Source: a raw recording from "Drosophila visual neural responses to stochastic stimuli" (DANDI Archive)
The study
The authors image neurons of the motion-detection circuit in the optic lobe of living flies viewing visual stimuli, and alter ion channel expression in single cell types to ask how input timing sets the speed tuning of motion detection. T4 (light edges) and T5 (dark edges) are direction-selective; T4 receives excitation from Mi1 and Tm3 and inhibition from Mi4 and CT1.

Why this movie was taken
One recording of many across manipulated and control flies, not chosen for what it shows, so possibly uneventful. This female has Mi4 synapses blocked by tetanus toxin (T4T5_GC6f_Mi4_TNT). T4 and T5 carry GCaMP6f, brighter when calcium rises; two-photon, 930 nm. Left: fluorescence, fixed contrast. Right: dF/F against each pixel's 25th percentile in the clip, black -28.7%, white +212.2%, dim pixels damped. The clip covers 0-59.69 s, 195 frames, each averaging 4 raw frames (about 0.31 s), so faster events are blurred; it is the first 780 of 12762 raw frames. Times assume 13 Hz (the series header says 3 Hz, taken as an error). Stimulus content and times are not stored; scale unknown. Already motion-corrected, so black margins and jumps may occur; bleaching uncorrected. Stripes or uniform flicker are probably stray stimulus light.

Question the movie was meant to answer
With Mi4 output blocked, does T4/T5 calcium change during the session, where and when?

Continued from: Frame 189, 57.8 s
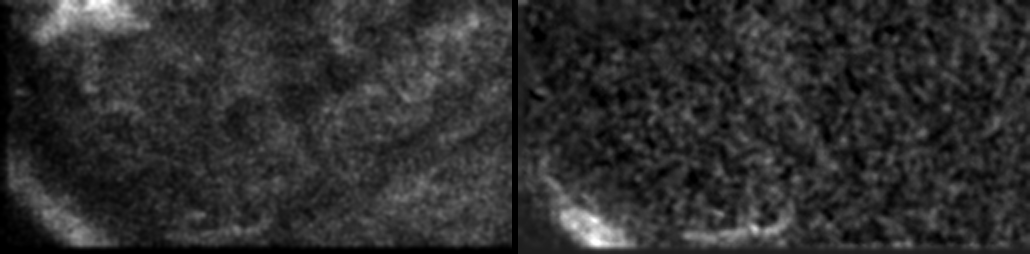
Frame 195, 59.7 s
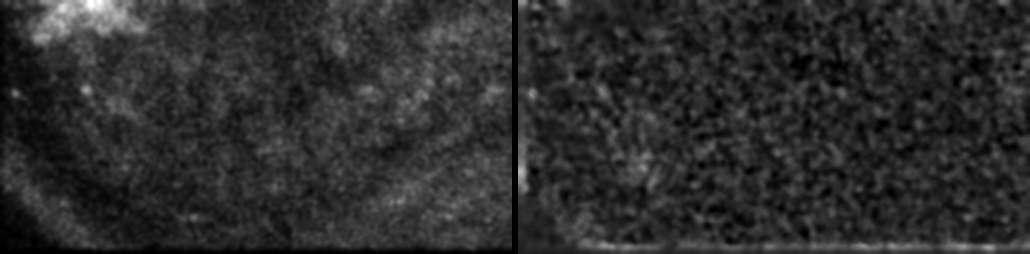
Calcium clears from the curved border band as a small group of T4/T5 processes beside it takes in calcium, in the last second of the clip. The band and its strand stay high to 58.5 s and are near baseline by 59.4 s; the fall starts before the largest shift of the tissue, at 59.1 s, so clearance explains it better than movement. One punctum between the dense patch and the border appears at 58.5 s, weakens at 58.8 s, then is strong at 59.1 and 59.4 s with a faint ring of haze beside it, also visible in fluorescence. By 59.7 s mainly haze remains. The tissue is displaced at 59.1 s but not at 59.4 s, so the punctum is probably real.

This repeats the order seen about 24 s earlier, when the band peaked at 33.8 s and puncta in the same neighbourhood followed at 34.5 to 34.8 s. A recurring brightening stimulus crossing the same columns would explain it.

Across the minute, with Mi4 release blocked, T4/T5 calcium rises in sparse, local bouts of about one to four seconds and returns to rest. Without logged stimuli and matched controls, Mi4's effect on tuning cannot be judged.

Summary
T4 and T5 compute motion direction by combining inputs with different delays. Mi4 normally supplies T4 with slow GABAergic inhibition, which is blocked here, while Mi1 and Tm3 excitation and CT1 inhibition should remain. Most of the labelled neuropil stayed near its resting calcium, broken by brief, local bouts. Processes beside the dense patch were high at 0.3-1.5 s, and a far-border group at 8.0-8.9 s. Two groups rose at 12.3 s; the strongest peaked at 12.9 s as activity spread toward the far half by 13.8 s, with a haze lasting to about 15 s. The processes beside the dense patch fired again at 24-28 s, and a thin process in the far half at 27.4 s. The curved border band filled at 33.2-34.8 s. The broadest bout, 35.1-37.5 s, travelled from the far half through a middle patch to an arbor on the dense-patch side, with parallel neurites active along the way. Further rises came at 49.5-52 s beside the dense patch, at 56.0-57.5 s in a branched far-half process, and at 57.5-59.4 s in the band and then its neighbours. Bouts lasted roughly one to four seconds, as calcium entered and was probably then pumped out.

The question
The movie answers partly. T4/T5 calcium does change with Mi4 output blocked, in the bouts listed above, mostly beside the dense patch and in the middle neuropil, at times in the far half and border band. The frames at 12.9, 13.5, 36.0 and 36.6 s show it best, because adjacent groups change in opposite directions, which stray light would not produce. The band's rises at 33.8 and 57.8 s are also probably calcium: landmarks stay in place, and larger displacements do not brighten it. Only the cluster at 0.0 s is insecure. The activity is probably stimulus-driven. A weak, diffuse background light rises near 8-13, 33-34 and 57-59 s and falls near 22-27 and 44-50 s, and two control flies and two other Mi4-blocked flies show similar changes, with bouts near 12, 24, 34 and 46 s. Brief, separated bouts are therefore not a sign of Mi4 loss. Because dF/F uses a baseline from this clip, steadily raised calcium would be missed. Stimuli are not logged and imaging planes differ between flies, so no effect can be attributed to Mi4.

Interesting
First, the same sites recur about every 24-25 s. The middle groups respond near 13 and 36 s and the border band near 34 and 58 s, when background light rises; processes beside the dense patch respond near 25 and 50 s, when it falls. These may be T4 and T5, which other work shows prefer light and dark edges (PMC7069908). I am fairly sure of the recurrence, much less of the cell types; imaging T4 or T5 alone with logged stimuli would test it.

Second, activity travels. From 35.1 to 37.2 s its centre moved steadily from the far half toward the dense patch, about a quarter of the field; from 12.9 to 13.8 s it moved the other way, over a shorter path. Edges crossing retinotopic columns in opposite directions would do this. Confidence is high for the first passage, moderate for the second; receptive-field mapping would test it.

Third, calcium appears along thin neurites as well as in arbors, as in the parallel strands of 36.6 s, so signals may spread through whole neurons. I am moderately sure of the strands, less of their continuity; volumetric imaging with a calcium-independent red label would help.

